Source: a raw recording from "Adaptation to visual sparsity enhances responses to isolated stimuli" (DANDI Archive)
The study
The authors use two-photon imaging of genetically targeted motion-vision neurons in the optic lobe of living, head-fixed Drosophila viewing light and dark patterns. They ask whether and how these neurons adapt to stimulus sparsity, that is, whether contrast changes are rare and isolated or dense.

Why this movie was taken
It is one of many recordings collected across ON- and OFF-pathway cell types, not chosen for what it shows, and may be uneventful. Tm2 neurons (OFF-pathway medulla cells) express GCaMP6f (brighter = more calcium) in a 2-7-day-old female (w/+; R28D05AD/UAS-GC6f; R82F12DBD/+). Single plane. Top: background-subtracted fluorescence. Bottom: difference from each pixel's clip median (grey none, white brighter, black dimmer). First 59.69 s of 15 min; 195 frames, each averaging 4 raw frames at a stated 13 frames/s (about 0.31 s per frame; the file also carries a conflicting rate of 3). Stimulus identity and times, and scale, are not recorded. Both panels are smoothed; alignment jumps were undone in 124 raw frames, and some whole-image jumps may remain. Speckle is photon noise; paired black and white edges may be motion, faint stripes stray stimulus light. Bleaching was not corrected.

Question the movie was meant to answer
Does Tm2 calcium change during visual stimulation, and if so where, when and in which direction?

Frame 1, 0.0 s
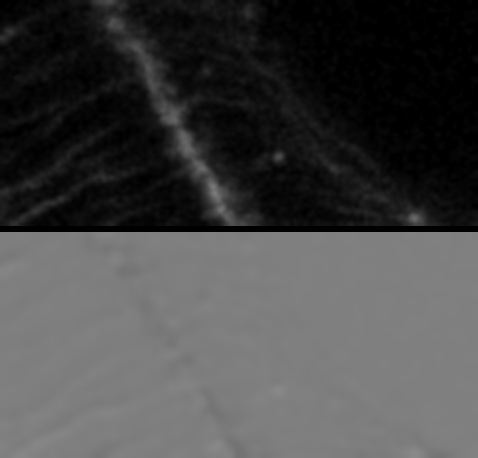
Tm2 neurons are columnar cells, roughly one per medulla column, so each samples one point in the fly's visual field. From other work, photoreceptors drive L2 lamina neurons, which excite Tm2. Tm2 depolarises when light dims, then relays this OFF signal through its axon to the lobula, where it is one of the main inputs to the direction-selective T5 cells. Depolarisation opens voltage-gated calcium channels, so GCaMP6f brightens, lagging and smoothing the voltage; at about 0.3 s per frame, brief transients will be blunted.

The labelled neurites make a continuous bright band of dense arbors or terminals, where many columns' processes pack into one layer. Thin, roughly parallel fibres approach it from one side, and sparser processes lie on the other. Which layer this is cannot be settled from one plane; a lobula terminal layer supplied by incoming axons is possible, as is a medulla layer.

Tm2 calcium now looks close to its typical level for the clip: the difference panel is almost uniformly grey, with only a slight dark trace along the band and faint pale fibres, which could be small displacement. The band's brightness reflects neurite density and indicator as well as resting calcium. The experiment asks whether individual columns respond to contrast changes, and whether responses depend on how sparse those changes are.

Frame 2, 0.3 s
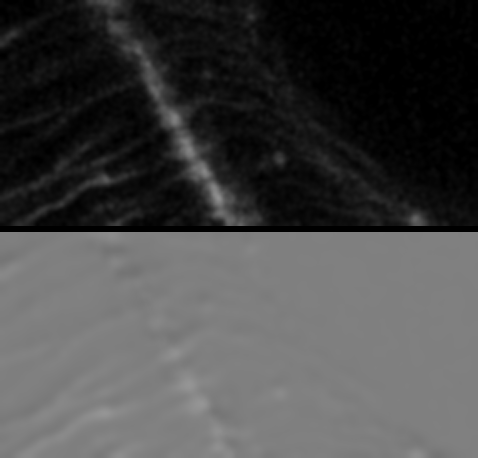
Tm2 calcium may have risen slightly in some columns, but the tissue probably also moved, so I would not call this a visual response yet. Several patches along the middle and lower part of the dense layer are brighter than at 0.0 s and now sit a little above their clip medians, while the upper part stays near its usual level. Neighbouring columns depolarising after local dimming could produce such a patchy rise, since each Tm2 cell sees its own point in space.

The thin fibres argue for caution. They look sharper, and some follow slightly different paths, with a process now visible between two others where it was indistinct before. Calcium can brighten an axon but cannot reroute it within 0.3 s, so a small brain movement has probably brought slightly different neurites into the focal plane. A real calcium response should persist or decay in the same columns while the fibres hold still.

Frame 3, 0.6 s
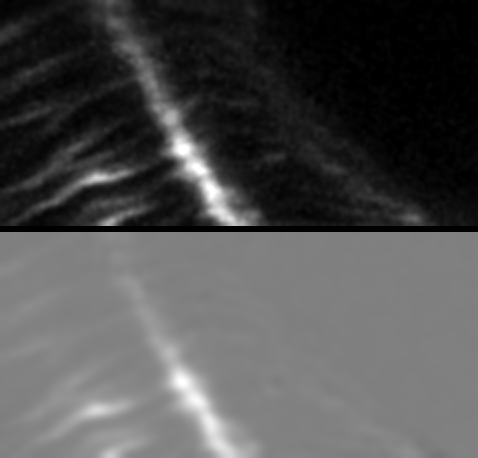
Tm2 calcium is now rising strongly in a group of neighbouring columns. The middle and lower stretch of the dense layer has brightened well beyond its level at 0.3 s, while the upper stretch rises only weakly. Several thin fibres approaching the active stretch brighten too, so calcium is probably entering both the fibres and the dense arbors or terminals of these cells. The sparser processes on the far side barely change, which argues against a global brightness shift.

The fibres have again shifted or blurred slightly, so some movement persists, but displacement alone would pair the bright band with a dark edge, and none appears. A focus change could still contribute. The patches I treated cautiously at 0.3 s lie in the same stretch and now look like the probable onset of this rise.

The likely cause is L2-driven depolarisation after dimming in the part of the visual field these columns sample, opening voltage-gated calcium channels. With no stimulus record, that remains an inference.

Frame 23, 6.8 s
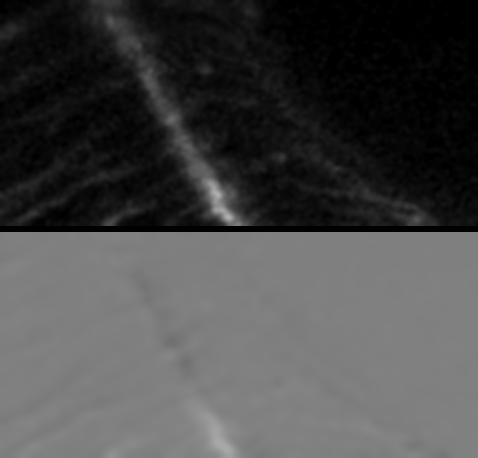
The Tm2 columns have completed two shared calcium transients since 0.6 s, and the lowest ones are just starting to rise again. The first peaked at about 0.9 s, when the upper columns joined, and faded over some three seconds. The larger surprise follows: the lower columns lead weakly at 4.6–4.9 s, and at 5.2 s the whole layer, including its uppermost columns, stands at two to three times its clip median, with many fibres bright too. Neurites hold nearly the same positions from 4.9 to 5.2 s, so this is a calcium response and not movement. Broad dimming that excites these columns through L2 is the likely cause.

After 5.2 s the layer loses about half its rise within 0.3 s and is near its median by 6.5 s. The indicator can therefore fall quickly here, so the slow decline after 0.9 s probably reflects Tm2 input that tapered gradually. At 6.8 s the middle columns sit slightly below their median, while the lowest ones, back at median at 6.2 s, have risen above it, as they did at 4.6 s before the others followed.

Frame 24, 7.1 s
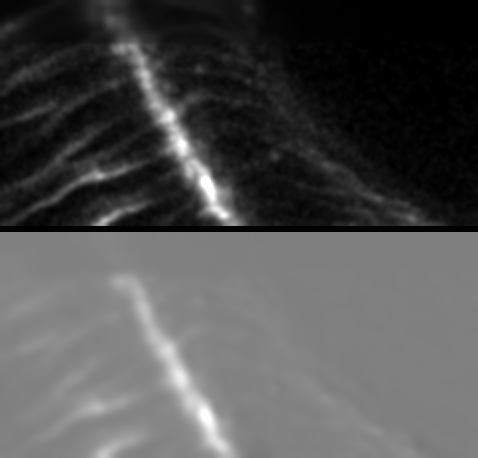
Nearly all the Tm2 columns in view join one abrupt calcium rise, about two seconds after the one at 5.2 s. Within about 0.3 s the middle columns go from slightly below their clip median to far above it. The lower columns, already rising at 6.8 s, brighten further, and several connected fibres rise too. A broad dimming that depolarises many Tm2 cells together could do this, and the uneven bright patches suggest that columns differ in response or in labelled membrane.

The tissue is also slightly displaced in the picture: fibres sharpen, and a curved far-side process becomes visible beside the middle columns. A focus shift could therefore account for part of the brightening, though sharpening alone would not readily brighten the whole band this much. The uppermost columns cannot be judged, because their apparent silence ends at a straight edge crossing tissue and background alike, where realignment left the image blank. Decay in the same columns, as after 5.2 s, would support a real response.

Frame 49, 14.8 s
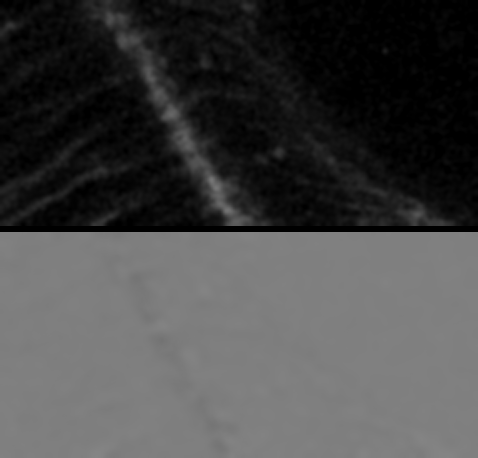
The Tm2 population is cycling between low and high calcium as a group, on a beat of about two seconds. After the rise at 7.1 s, strong transients reach most of the layer at 9.2, 11.1–11.4 and 13.2 s, each falling to or slightly below the clip median before the next; now the columns are low again. The same middle and lower patches usually brighten most, with the same incoming fibres, while tissue-free background stays flat. That regular recurrence makes calcium convincing, although stimulus-locked movement could still add to it. The uppermost columns, unreadable at 7.1 s, are raised by 7.7–8.0 s and join again at 13.5 s.

Repeated broad dimming, probably full-field flicker, would depolarise all these columns together through L2. Each brightening step would then end that excitation and let calcium be cleared within roughly a second, before the next rise. Peak size varies from pulse to pulse without a steady fall, so these cycles show no clear adaptation.

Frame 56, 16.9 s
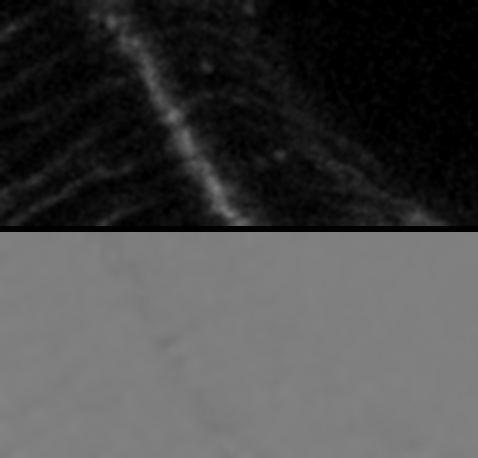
The Tm2 population completes another shared calcium transient, on time for a two-second cycle. From baseline at 14.8 s, the columns and their fibres rise by 15.1 s and peak at 15.4 s, when the uppermost columns are bright too. The half-rise is reached within about 0.1 s along the layer, no more than the sampling can resolve. The fall is less even: the lower columns fade first, being weaker than the upper and middle ones at 16.0 s, and by 16.9 s the whole layer sits at or slightly below its clip median.

So nearly simultaneous a rise favours full-field dimming over an edge crossing the columns in turn. The uneven fall may reflect local differences in drive or in how quickly columns clear calcium.

Far-side processes brighten and dim too, with little displacement, so they probably carry calcium signals as well; the curved one that appeared at 7.1 s may have been at least partly showing calcium.

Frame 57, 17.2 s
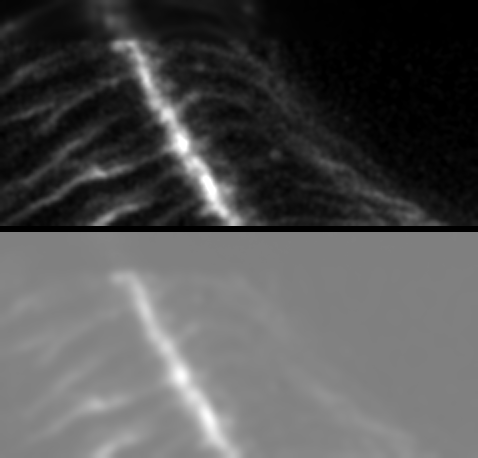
The Tm2 columns fire another strong, shared calcium transient within one frame of being at baseline. The middle and lower columns rise most, the readable upper columns join in the same step, and incoming fibres and far-side processes brighten too, while tissue-free background stays flat. Calcium is therefore probably rising along much of each cell, consistent with L2-driven depolarisation opening voltage-gated channels. I see no stagger between columns here, which suits dimming of the whole field.

The tissue is slightly displaced as well: fibres sharpen and shift, and two small far-side spots shift and fade while their surroundings brighten. Refocusing may add to the rise, but no dark edge flanks the layer. The uppermost columns are unreadable again above the straight realignment edge.

This is the seventh transient in a series at 5.2, 7.1, 9.2, 11.4, 13.2, 15.4 and 17.2 s, close to one every 2.0 s. Tm1 cells in another fly of this study pulse within about 0.3 s of the same beat, and ON-pathway Mi1 cells in two more flies peak at other phases. That is expected if a shared full-field light–dark flicker drives them.

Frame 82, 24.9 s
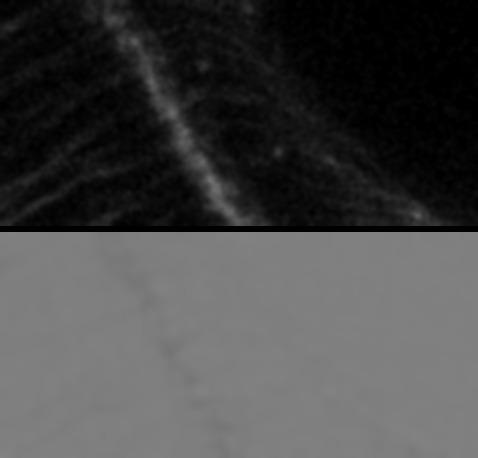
The Tm2 population has gone quiet: after the 17.2 s transient its columns do not rise again. By 18.5 s the dense layer and its fibres have lost nearly all of that increase, with only the upper columns marginally above their clip median. From 18.8 s until now every part of the layer, including the uppermost columns, which can be read again, stays at or slightly below its median without a single transient.

The two-second beat has therefore stopped. The likeliest cause is a pause or change in the stimulus: without dimming, L2 excitation falls and calcium is cleared. Adaptation would more likely have shrunk successive responses, but the seven pulses showed no steady decline. The slight dip below median is a low resting state, because the median itself includes many active moments; it is not clear evidence of inhibition. The far-side spots look distinct again, so the small displacement at 17.2 s has probably reversed.

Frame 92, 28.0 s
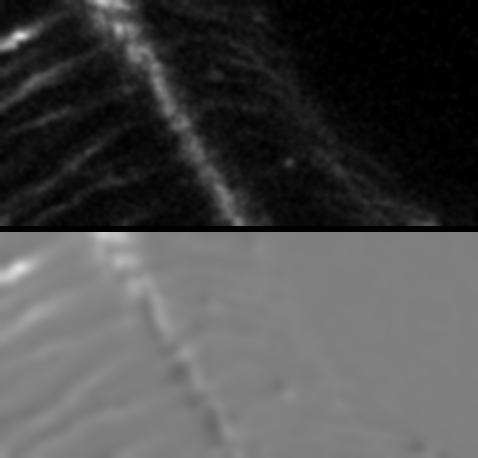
The Tm2 population ends its quiet period with a rise confined mainly to the upper columns, unlike earlier transients that favoured the middle and lower ones. The layer stays near its clip median through 27.1 s. The uppermost incoming fibre brightens faintly at 27.4 s, while its neighbours remain quiet. By 28.0 s that fibre, the next ones below it and the upper dense layer are all bright, the effect weakening toward the lower columns. Calcium is probably rising in Tm2 cells whose part of the visual field has just dimmed locally, through the same L2 drive.

The picture is clearly displaced too, whether by the brain or by image alignment: a far-side spot moved without growing brighter, and dark edges now flank the middle and lower layer, so there displacement explains most of the change. Once that displacement is allowed for, the upper columns remain well raised and the lower ones unchanged, although the sharper neurites mean refocusing may contribute. Whether activity next spreads to lower columns would help separate a moving edge from a local response.

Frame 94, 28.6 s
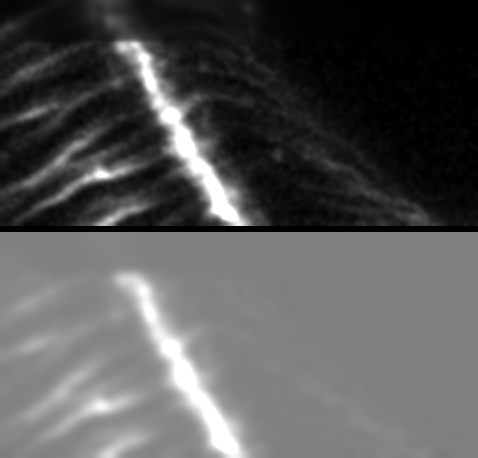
The Tm2 population answers the question left at 28.0 s: the calcium rise spreads along the layer from upper to lower columns. By 28.3 s the upper layer is strongly raised and the middle is starting, while the lowest columns remain near their clip median. By 28.6 s the middle and lower columns are very bright. This order over about 0.6 s is too slow for scan lag and favours a dark edge sweeping the visual field, recruiting columns in turn through L2, over a local or full-field response.

The fibres lead the layer: the uppermost fibre is already fading at 28.3 s, and the lower fibres brighten then, before their neighbouring terminals or arbors. Thin neurites may load calcium faster, or the fibres may belong to other columns.

The picture shifts slightly again by 28.6 s, but the order survives when that displacement is allowed for. Brightness is clipped at 28.6 s, so the size of the last step is unknown, and the uppermost columns are unreadable above the straight realignment edge.

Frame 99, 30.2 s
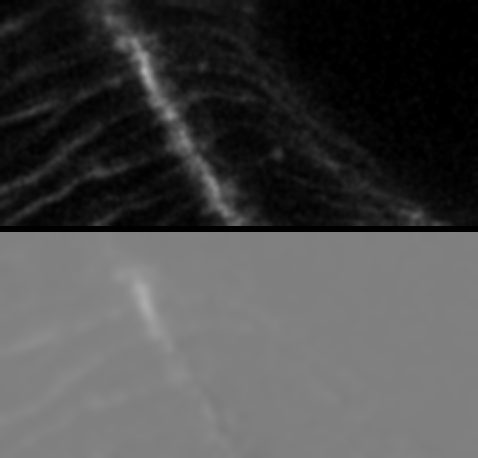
The Tm2 columns clear their calcium roughly in the order they gained it, strengthening the case for a sweep along the layer. The lowest columns peak last, at 28.9 s, when the upper ones are already fading. By 29.2 s the upper layer has lost much of its rise while the middle and lower columns stay very bright, and all have fallen steeply by 29.5 s. The neurites keep nearly the same paths from 28.6 to 29.5 s, so refocusing cannot explain this staggered decay. A dark edge crossing neighbouring receptive fields would excite each column briefly through L2, then leave pumps and buffers to lower its calcium over roughly a second.

The decline then stalls in the upper columns. They stay nearly twice as bright as their clip median at 29.8 and 30.2 s, while the lower columns drop from modestly raised to their median. Neurites barely move between these moments, so the upper columns are probably receiving renewed or prolonged excitation, perhaps from a second sweep that is just starting; spread to lower columns would support that.

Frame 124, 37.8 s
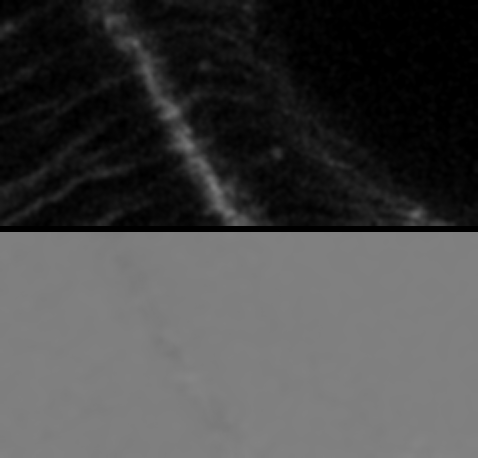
The Tm2 columns show a second, uneven response and then go quiet. The upper plateau of 30.2 s collapses by 30.5 s, just as the lowest columns surge, standing at nearly three times their clip median at 30.5–30.8 s before fading to a small excess by 31.4 s. The middle columns rise only weakly, peaking at about 30.8 s. This handover supports a calcium response over movement, since neurites keep nearly the same paths. A second dark edge crossing the receptive fields in the same order, through L2, would explain it, though so faint a middle step leaves two local dimmings possible. The lowest columns reach at most about two-thirds of their earlier rise, whose brightness was clipped; a different stimulus could cause that as easily as adaptation.

From 32.3 s calcium lies close to or slightly below the clip median, apart from a weak, brief rise in lower columns at about 36.9 s. As after 18.5 s, excitation has probably stopped, perhaps during a gap between stimuli.

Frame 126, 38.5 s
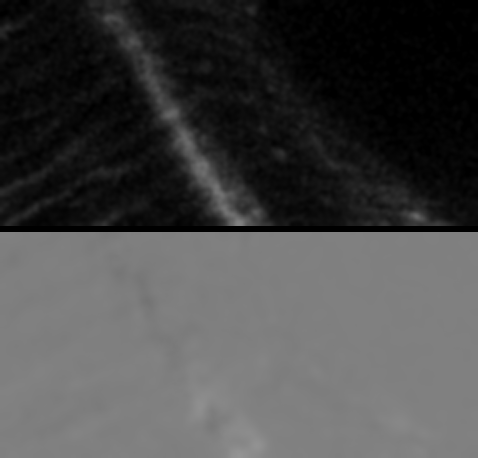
The Tm2 columns stay quiet through 38.2 s, then the lowest ones may begin a weak calcium rise at 38.5 s. The lower dense layer moves slightly above its clip median, as do, very faintly, the lower incoming fibres and the far-side processes nearby, while the upper columns remain at or just below theirs. If this is calcium, the lowest columns lead this time, the reverse of the sweep at 28.0–28.6 s. A dark edge entering from the opposite side of the visual field, or local dimming there, could recruit them first through L2.

Movement is an equally plausible explanation. The layer looks wider on its far side, upper fibres and a far-side spot blur, and the pale patches surround a darker strip, as expected if different neurites came into focus. The gain is also far smaller than in earlier transients. Growth in the lower columns followed by spread to the upper ones would support a reversed sweep.

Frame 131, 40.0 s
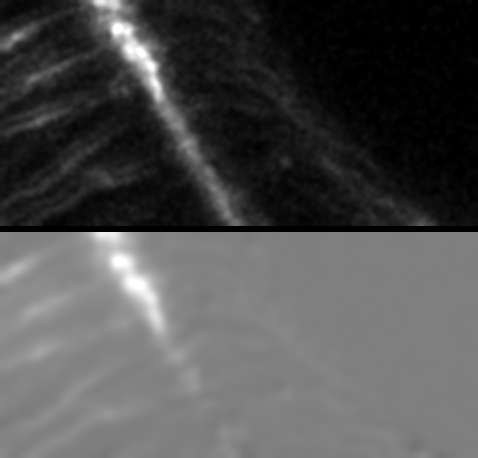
The Tm2 columns settle the doubt at 38.5 s: calcium sweeps along the layer in reverse, from lower columns to upper ones. The lowest columns surge by 38.8 s, the middle ones join by 39.1 s and the upper layer brightens from 39.4 s. By 39.7 s the lowest columns are fading fast, and by 40.0 s the upper ones are brightest while the lower layer nears its clip median. Neurites hold similar paths from 39.1 to 39.7 s, so movement cannot explain this handover. A dark edge crossing the receptive fields in the opposite direction, exciting each column through L2, probably can. Responses to both orders fit Tm2 as a non-directional input to T5.

The lower fibres now lag the neighbouring layer, staying bright as it fades, whereas at 28.3 s they led it. That argues against my faster-loading idea: fibres slanting toward the upper layer probably belong to columns farther up.

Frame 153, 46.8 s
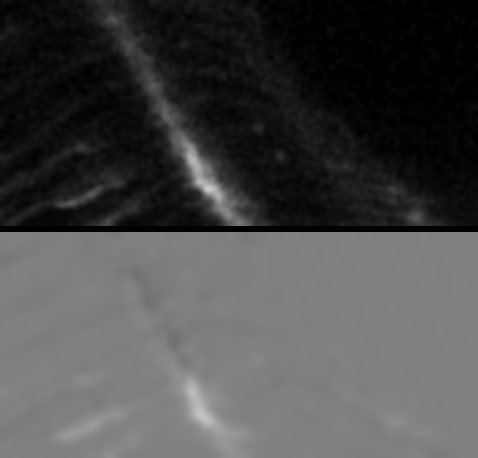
The Tm2 columns finish the reversed sweep, give a weaker second response, rest for several seconds, and then a group of lower columns becomes active. The uppermost columns are brightest at 40.0–40.3 s and have lost most of their calcium by 40.9 s, when the middle columns are back near their median. The middle columns then rise again at 41.2 s, and the upper ones peak at about 41.8 s before fading. That renewed rise cannot be slow clearance. Its spread hints at another lower-to-upper passage of L2 excitation, though it is small. From 43.4 s the whole layer lies close to its clip median, and by 45.5 s it is slightly below, consistent with a pause in excitation.

At 46.8 s the lower columns brighten clearly, along with a nearby incoming fibre, while the upper columns stay low. The picture is displaced or blurred too: the quiet upper and middle layer shows paired pale and dark edges. The lower gain has no matching dark edge, so it probably includes real calcium entry after local dimming. A new sweep starting from the lower columns is plausible, but an upper-to-lower sweep that has already left the upper columns is not excluded; spread upward would favour the former.

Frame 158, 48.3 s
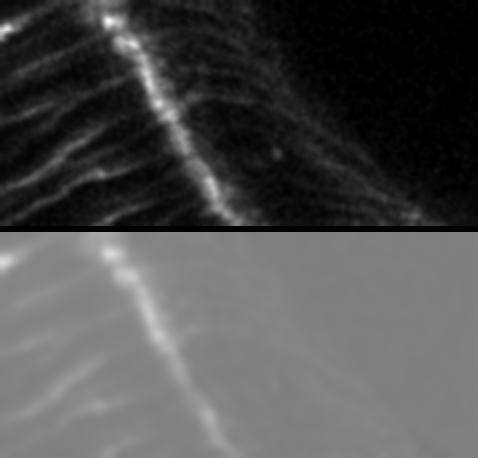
The Tm2 columns answer the question left at 46.8 s: a second calcium sweep runs along the layer from the lower columns to the upper ones. The lower columns surge by 47.1 s while the upper ones stay near their clip median. The peak reaches the middle columns by 47.4 s and the upper columns and uppermost incoming fibre by 47.7 s. The lower layer is back near its median at 48.0 s while the upper stays bright, and now the upper is fading too.

A dark edge repeating the direction of the 38.8–40.0 s sweep would recruit columns in turn through L2, leaving each to clear calcium over about a second. The lower fibres again outlast their neighbouring layer, fitting a route to columns farther up.

The tissue is poorly held: fibres look doubled at 47.1 s and smeared at 47.4 s, so positions then are approximate, and at 47.7–48.0 s the picture is displaced along the layer. The ordered handover spans far more of the layer than that displacement. The lower columns' slight new rise now may be refocusing or a further weak response.

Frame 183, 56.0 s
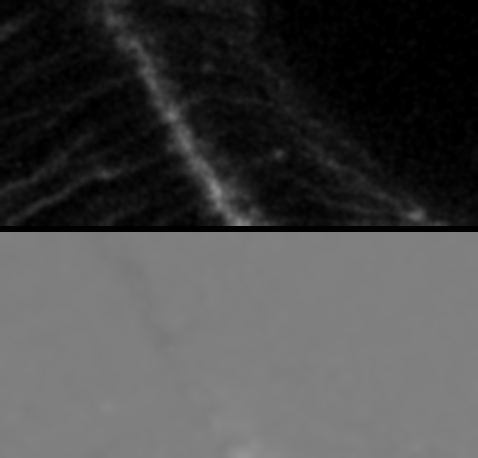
The Tm2 columns finish their upward sweep, respond once more, weakly, at the lower end, and then rest. At 49.5 s the upper layer keeps only a slight calcium excess while the lower layer has dipped just below its clip median. The lowest columns then rise from 49.8 s to a maximum of about three-quarters above their median at 50.5–50.8 s, far smaller than the sweep before, and are back at median by 51.7 s. The neurites hold similar paths, so this is probably renewed L2-driven excitation. It reaches the middle columns only faintly, at 50.8 s, and the upper ones show little more than a brief flicker at 50.5 s, so no sweep along the layer can be claimed. A small or faint dark feature near the lower columns' receptive fields would fit; adaptation cannot be separated from a weaker stimulus.

From 51.7 s calcium lies at or slightly below median almost throughout, as expected when excitation pauses and clearance finishes. The lowest columns gain a little at 54.2 s and again at about 55.4 s, while the upper layer stays low, and by now that small excess has nearly gone. This resembles 38.5 s, just before a sweep, but gains so small could also be refocusing.

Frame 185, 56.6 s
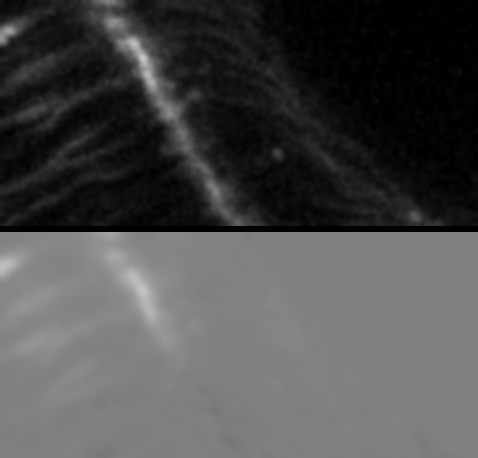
The Tm2 columns begin a new calcium sweep, but from the upper end, so the weak rise that was fading in the lowest columns at 56.0 s was not its start. That excess has gone by 56.3 s and was probably refocusing. At 56.3 s the uppermost incoming fibre is already bright and the uppermost layer is starting to rise. By 56.6 s the upper layer is strongly raised and the next fibres down are brightening, while the lower layer stays at or slightly below its clip median.

A dark edge is probably crossing receptive fields in the same order as at 28.0–28.6 s, exciting columns in turn through L2. The fibres run ahead of the layer beside them again, as expected if they slant toward columns farther up that are excited first.

The upper fibres look smeared at 56.6 s and most of the curved far-side process is lost, although the layer itself is not displaced. A small focus change or averaging of imperfectly aligned images could cause that, but neither would brighten one end of the layer alone, and the rise began at 56.3 s while most neurites held their paths. Spread to lower columns would confirm the direction.

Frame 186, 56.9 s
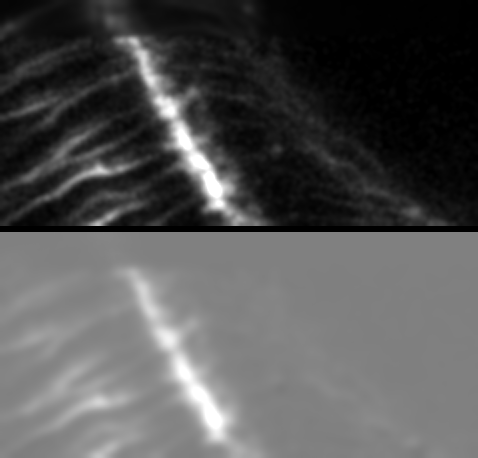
The Tm2 columns confirm the direction left open at 56.6 s: the calcium rise spreads from the upper columns into the middle and lower ones. The middle and lower layer goes from near its clip median to very bright within one frame, the readable upper layer stays raised, and the lowest end has gained less, as if the front is only now reaching it. The lower incoming fibres also brighten strongly. The order and pace match 28.0–28.6 s, the rise taking about 0.4 s to travel the readable layer each time, so a similar dark edge has probably crossed these receptive fields again, exciting each column through L2. The response is still strong about 28 s later, but clipped brightness and displacement prevent any test of adaptation.

The picture shifts slightly too: neurites sharpen, a far-side spot fades, and the uppermost columns and fibre are unreadable above the straight realignment edge. Refocusing may therefore exaggerate this step and reveal some lower fibres, and ordered decay, upper columns first, would separate the two.

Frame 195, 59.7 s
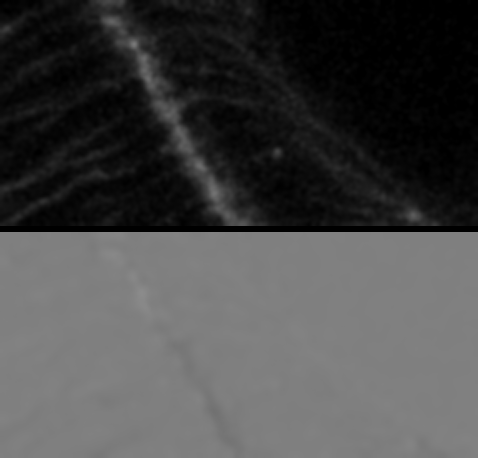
The Tm2 columns complete the upper-to-lower sweep and clear their calcium, supplying the ordered decay I wanted at 56.9 s. The lowest columns are still gaining at 57.2 s while the upper layer fades slightly. By 57.8 s the whole layer has fallen steeply and only a patch of lower columns stays very bright. Neurites hold nearly the same paths across those moments, so refocusing cannot explain the handover. A dark edge leaving the last receptive fields, ending L2 drive and letting pumps and buffers lower calcium, probably can.

By 58.5 s only a slight excess remains, and from 58.8 s to now the upper columns, readable again, sit marginally above their clip median and the lower ones just below. No clear second sweep follows, unlike the one that began at about 30.2 s, though a brief one could be missed.

Over this minute, Tm2 calcium rises transiently from a low resting level, sometimes nearly in unison and sometimes in sequence either way along the layer. Without stimulus times, adaptation cannot be judged.

